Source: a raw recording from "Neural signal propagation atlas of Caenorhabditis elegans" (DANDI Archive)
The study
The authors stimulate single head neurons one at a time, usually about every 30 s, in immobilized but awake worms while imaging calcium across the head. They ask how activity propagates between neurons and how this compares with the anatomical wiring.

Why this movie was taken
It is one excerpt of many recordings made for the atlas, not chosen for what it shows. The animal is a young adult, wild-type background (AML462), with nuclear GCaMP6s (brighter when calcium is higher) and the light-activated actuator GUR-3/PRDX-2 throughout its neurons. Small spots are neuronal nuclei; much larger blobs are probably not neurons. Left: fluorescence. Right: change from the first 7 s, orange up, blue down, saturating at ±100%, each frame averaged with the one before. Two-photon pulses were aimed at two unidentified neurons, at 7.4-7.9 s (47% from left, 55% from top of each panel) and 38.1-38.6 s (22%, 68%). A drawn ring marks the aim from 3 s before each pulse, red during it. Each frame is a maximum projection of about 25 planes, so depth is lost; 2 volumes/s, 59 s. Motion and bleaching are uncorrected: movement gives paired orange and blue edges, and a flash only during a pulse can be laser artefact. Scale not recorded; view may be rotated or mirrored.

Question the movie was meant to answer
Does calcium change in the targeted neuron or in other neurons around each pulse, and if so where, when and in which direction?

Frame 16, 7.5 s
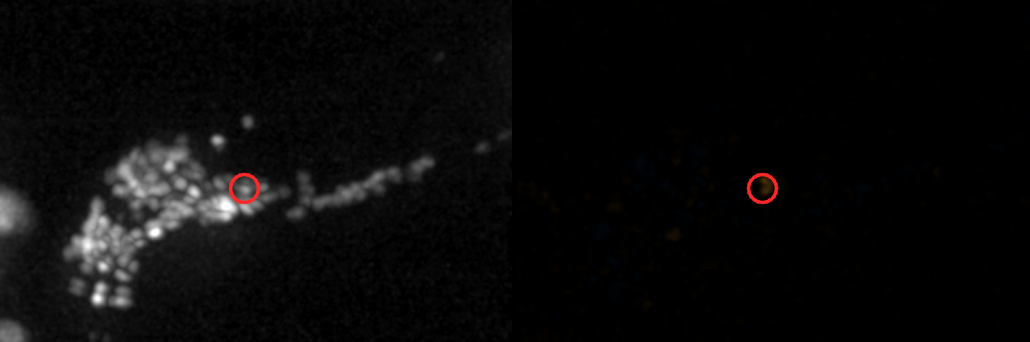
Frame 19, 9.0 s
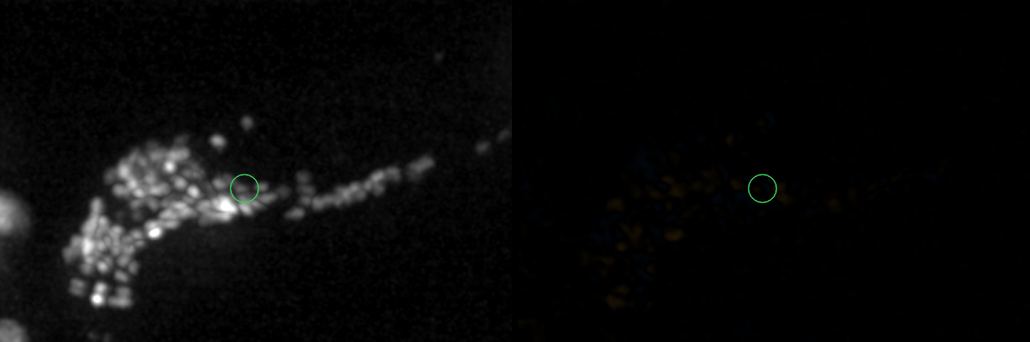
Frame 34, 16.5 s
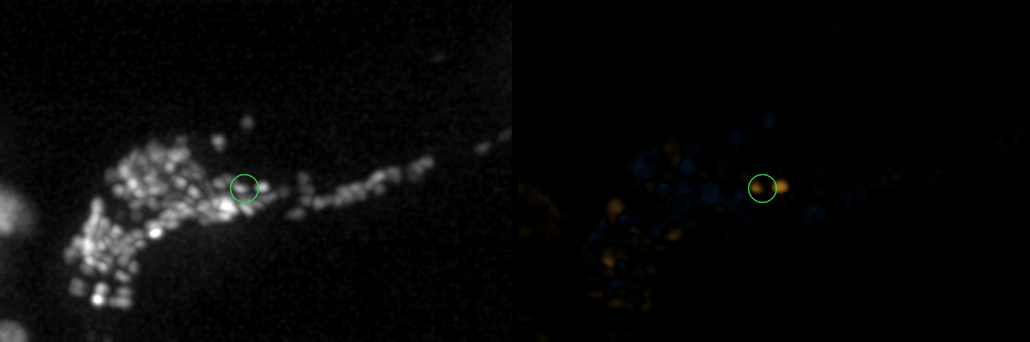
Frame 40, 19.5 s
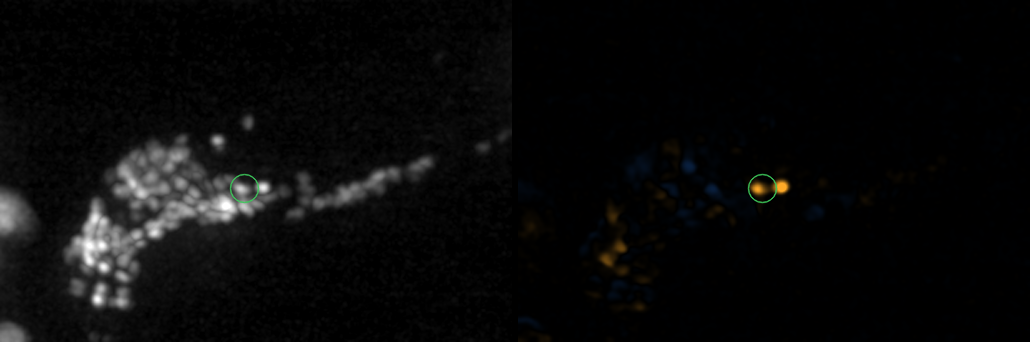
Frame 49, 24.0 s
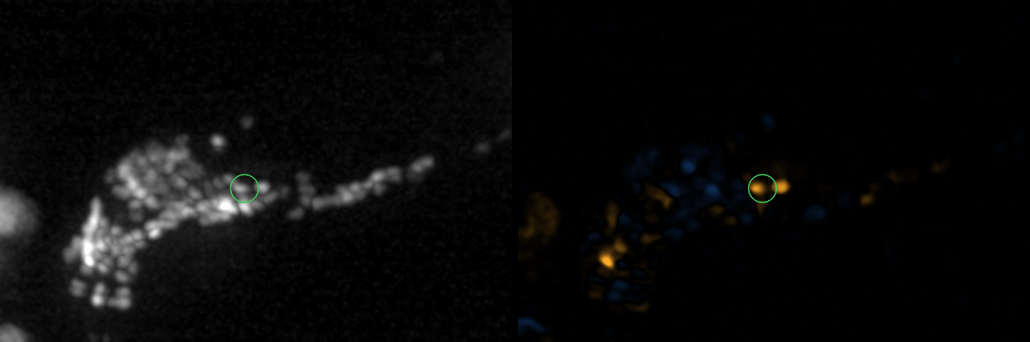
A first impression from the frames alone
The neurons that rose at the first target flank the aim point and do not coincide with the flashed spot. In the close-ups, the glow at 7.5-8.0 s lies at or slightly to the ventral-cord side of the ring centre. The later in-ring rise, clear by 16.5 s, lies on the opposite (head) side of the ring. Its partner lies just outside the ring on the cord side, and the centre stays near baseline between them through about 35 s. The notes treat the flashed and rising in-ring nuclei as one cell, but these positions suggest otherwise. If so, the aimed neuron showed at most a brief tail while two neighbours became strongly active. This could reflect off-target activation, fast coupling from a target whose own nuclear calcium barely changes, or an unrelated state switch. Overlap in depth and the averaging of volumes limit certainty.

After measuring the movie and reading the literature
Off-centre laser flash; aimed nucleus probably rose
A laser flash sat to one side of the worm nucleus that later brightened, but the glow left just after the pulse was on that nucleus, so it is probably, though not certainly, the one that was aimed at.

The test that would decide this, segmenting the raw volumes against the laser's recorded depth, could not be run. What follows is one pulse in one animal, seen as a projection.

The reader saw the flash on one side of the ring and the later rise on the other, and suggested that the aimed neuron stayed nearly silent while two neighbours fired. The displacement is real: the flash lies about 6 px to the cord side of the later rise, beyond resampling error and drift. The in-ring nucleus and one just outside the ring both reach about three times their starting brightness.

One key support fails. In the unaveraged images the glow at 8.0 and 8.5 s lies on the nucleus that later rises, not on the flash, and its pattern matches the later rise (0.88, 0.83), not the flash (0.07, 0.09). The reader's position at 8.0 s came from a panel that averages each frame with the one before. Nor does the ring centre stay at baseline. The flash itself lies partly over dark pixels and follows the nuclei poorly; it was off the ring centre in 11 of 11 pulses over six movies. Because only planes scanned during the pulse record it, a maximum projection can misplace it (inference).

Other measurements go against me. When the riser's shape is scaled out of the pre-pulse image, a weak shoulder remains near the flash, so a second dim nucleus may be there. Among 8 pulses with a clear in-ring late peak, this one has the largest gap between flash and peak, 0.49 of ring radius against 0.17-0.31. The tail ranks first of 82 nuclei only narrowly.

I therefore hold at about 65% that the aimed nucleus is the one in the ring, with a weak brief rise and a strong one 8 s later, and at about 25% that a hidden target lay beside it. What caused the late rise is untested. Delayed rises of 3.5-6.5 s followed pulses on four named targets in other excerpts, but here the untargeted partner led and other nuclei changed in the same period, which fits a network switch equally well.

The source paper describes targeting checks and says most close neighbours do not respond; I found no account there of this pulse. Projection, frame averaging and the choice of excerpt could all contribute to the appearance, and no new biology needs to be invoked.

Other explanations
1) Hidden dim target under the flash, two neighbours rising (reader's view): about 25%. For: a check shoulder and a check gap. Against: no resolved peak there; the tail lies on the riser.
2) The shoulder is background, out-of-focus light or the neighbour below, not a nucleus: compatible with the best explanation; untested.
3) Tail is noise or leftover light: about 20%. Against: not at flash position, lasts two frames. For: narrow rank, 3.87 against 3.63.
4) Cause of the late rise, a separate question: a network switch, about 50%. For: partner leads; about 12 other spots pass half-change, up or down, between frames 19 and 44; 8.0 s is the latest of 10 onsets. A slow consequence of the pulse, about 50%. For: delayed in-ring rises in other excerpts.
5) Direct off-target hit on the partner: about 5%; no sustained rise until about 14 s.
6) Direct coupling shown by shared flicker: rejected; 0.72 between the two, 0.71 with the whole image.

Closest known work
Nearest opened: PMC10632145 (passages). Same data; reports targeting checks and autoresponses. Differs: this single pulse is not discussed in what I read. What is left is one unresolved identity question, not a new phenomenon.
PMC11228852 (opened by keyword): strain design and crosstalk; nothing returned on delay or flash position.
Not opened, abstracts only: PMC13014349 (off-target holographic stimulation); PMC9521893 (GUR-3/PRDX-2 peroxide sensing).

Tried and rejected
Not possible: 3D segmentation and focus depth. Positions from the right panel rejected (frame averaging). Gaussian fits on quiet frames unstable. Baseline of frames 1-14 gave a weaker tail (z 3.4, still first of 125 nuclei); local baseline (frames 10-15, 20-26) used afterwards because brightness falls early, which favours the tail. Riser-subtraction and factorisation do not settle one nucleus or two: the subtraction is biased by background and ring pixels, and factors change with their number. Drift excluded. My first claim that this flash gap was not unusual is withdrawn.

